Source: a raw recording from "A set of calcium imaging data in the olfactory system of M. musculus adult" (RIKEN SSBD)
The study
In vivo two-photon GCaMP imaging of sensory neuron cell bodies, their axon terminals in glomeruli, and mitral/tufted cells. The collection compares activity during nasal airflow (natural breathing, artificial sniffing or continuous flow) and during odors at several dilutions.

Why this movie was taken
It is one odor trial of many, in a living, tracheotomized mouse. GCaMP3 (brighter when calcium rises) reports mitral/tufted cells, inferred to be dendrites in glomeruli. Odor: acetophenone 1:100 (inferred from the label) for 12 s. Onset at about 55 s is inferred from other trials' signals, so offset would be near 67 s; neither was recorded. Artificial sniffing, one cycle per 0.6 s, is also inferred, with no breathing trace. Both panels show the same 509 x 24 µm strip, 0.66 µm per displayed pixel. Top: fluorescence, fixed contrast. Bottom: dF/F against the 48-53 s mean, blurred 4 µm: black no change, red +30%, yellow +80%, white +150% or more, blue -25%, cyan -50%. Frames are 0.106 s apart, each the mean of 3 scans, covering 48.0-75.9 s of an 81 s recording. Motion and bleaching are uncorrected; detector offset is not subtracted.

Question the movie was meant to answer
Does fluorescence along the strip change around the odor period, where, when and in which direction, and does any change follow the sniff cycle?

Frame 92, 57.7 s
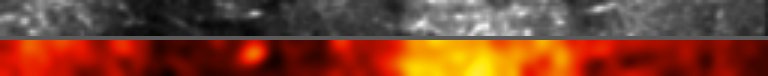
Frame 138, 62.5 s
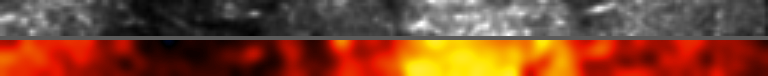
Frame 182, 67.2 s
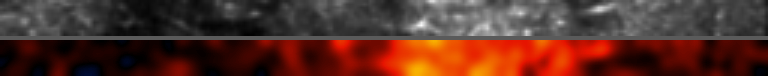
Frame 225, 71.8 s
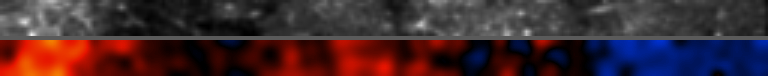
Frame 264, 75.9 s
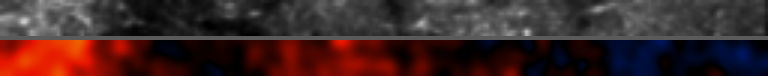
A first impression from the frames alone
A sniff rhythm appears after odor, following a silent gap, in a patch that had almost none before. Frames: before odor this patch swings only about 1-2%. After the last odor wave it is near its mean at 67.8 s. By 68.7-69.4 s its crests are clearly raised, and the kymograph through its border with the broad patch shows pulses that start after about a second, are strongest near 69-70 s and fade by about 73 s. Inference: odorant simply washing out should give waves that shrink steadily from offset, so a gap followed by stronger waves needs something more. Possibilities are sensory neurons leaving depolarization block or strong adaptation while some odorant remains, rebound from inhibition, or temporary sensitization to airflow. The patch's early, small and quickly trimmed odor response would suit block or strong adaptation at this high concentration.

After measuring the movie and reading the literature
After odor, one silent sniff, then pulses return
In four of four trials in one mouse, one small region of the brain's smell center skips a single sniff when a strong odor ends and then pulses with each sniff for about eight seconds, several times more strongly than before the odor.

What causes this is untested: no odorant trace, blank, lower dilution, airflow stop or sensory-axon recording came with these movies. What is seen is firm for one field.

Acetophenone drives four tuft-like regions of this strip, presumed to be mitral/tufted dendrites in separate glomeruli. Before odor the middle region follows the sniff only weakly (amplitude 0.03-0.06, close to the noise floor), whereas its neighbours pulse at 0.12-0.16. In four of four trials the first sniff after odor produces no wave in it (-0.02 to -0.06), the second produces 0.18-0.22 and the third 0.22-0.26; about eight seconds later 0.14-0.16 remains. The gap is thus one sniff, and the rhythm weakens without ending by 73 s. Crests grow mainly because the floor between them rises.

The display does not create this. Frames average three scans and there are 5.7 frames per sniff, enough to show waves in the left region during the silent sniff. The wave was measured in the unreferenced gray panel, so the color reference cannot produce it. Shifts are at most about 0.25 pixel, and the dark strip stays flat. Optical leak is unlikely, since pulsing neighbours did not drive this region before odor. The strip is a thin excerpt of one plane, so the rest of each glomerulus is unseen.

A falling odorant alone cannot give silence and then waves, so something briefly silences the region. My preferred account, at about even odds, is weak lingering odorant acting on a sensitive glomerulus after short adaptation or inhibition. This region responds first at odor onset in four of four trials, and just after odor its timing against the left region is odor-like. Against it, the region most strongly driven by odor shows afterwards no more than its pre-odor rhythm, the pulse map matches the onset response almost as well as later odor waves, and the delay to the left region drifts to about zero, as airflow drive could give. Depolarization block fits poorly: the first response is cut by half, but sniff waves then hold or grow. Silence is wider than this patch: broad loses two sniffs in four of four trials, and right stays near -0.3 for seconds.

The nearest opened paper, PMC13066794, reports persistent post-odor activity and suppression in such glomeruli, with odor-on and odor-off groups nearly exclusive. What remains as new is the one-sniff skip in dendrites active in both periods. The source paper could not be read and may plot it.

Decisive tests: photoionization trace at the nostril, clean-air valve switch, airflow stopped at offset, lower dilutions, and sensory axons imaged in the same glomerulus.

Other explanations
Airflow sensitivity unmasked or raised by odor (about 22%). For: rhythm still about 3 fold raised at the end; left airflow rhythm also raised and barely fading; middle-left delay moves to about zero. Against: waves in the middle patch decline while airflow continues; timing just after odor resembles odor timing. No airflow-stop test.

Second pulse or delayed leak of odorant from the delivery valve (about 13%). For: identical timing in 4 of 4. Against: no matching rise in right or broad, but a weak pulse reaching only a sensitive glomerulus is not excluded. No odorant trace.

Rebound from inhibition, or a circuit OFF response (about 10%). For: published post-odor activity in such glomeruli (PMC13066794). Against: patch was excited during odor and returns in sniff-locked waves.

Depolarization block or strong block-like adaptation during odor (about 3%). For: the first response (about 1.15) is cut to about 0.5 within a second. Against: sniff waves then hold or grow (0.16-0.17 to 0.18-0.20).

Lost breath (about 1%). Left pulses through the silent sniff in 4 of 4 (0.31-0.36 against about 0.40); slightly smaller, so a small flow change is not excluded.

Motion, bleaching, leak or sampling (about 1%).

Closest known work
Nearest: PMC13066794 (opened in passages). Same: two-photon imaging of mouse mitral/tufted dendrites in glomeruli, acetophenone among the odors, activity and suppression persisting after offset, rebound in glomeruli suppressed by odor. Differs: ON and OFF groups nearly mutually exclusive; here the same dendrites are excited in both. Left as new, for one field: a single skipped sniff followed by sniff-locked waves, with silences of different length in neighbouring patches.

PMC6397952 (opened in passages). Some mitral/tufted cells signal a fall in concentration between sniffs. Differs: spikes, concentration steps within odor.

PMC8474650 (opened in passages). Adaptation in bulb output; cites sensory recovery over seconds. Differs: repeated odor pulses.

PMC4585128 (opened in passages). Habituation after 30 s odor attributed to sensory neurons, recovery over minutes. Differs: far slower.

PMC8059884 (opened in passages). Glutamate input may return slowly after offset, facilitate, adapt or be suppressed across inhalations. Differs: no skipped sniff in passages read.

PMC3578271 (opened in passages). OFF calcium responses, in juxtaglomerular neurons.

PMC11908152 (opened in passages). Non-monotonic concentration responses of such glomeruli; no offset result in passages read.

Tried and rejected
- Pre-odor values for left and middle at extrapolated phase (0.10 and 0.022) understate the rhythm; the phase-free fit (0.16 and 0.03-0.06) replaces them.
- Depolarization block: waves do not shrink during odor.
- Lost breath: left continues.
- First post-odor wave hidden on the falling trace: deconvolution with an assumed 0.4 s decay shows none in trial 10 and a very small bump in trial 7. That call misaligned trials 9 and 6 by one sniff; corrected in checks.
- Column map as a test of odor drive versus onset response: not discriminating.
- Delay between patches as a test of odor versus airflow: odor-like at first, then near zero; not decisive.
- Unlisted movie refused.

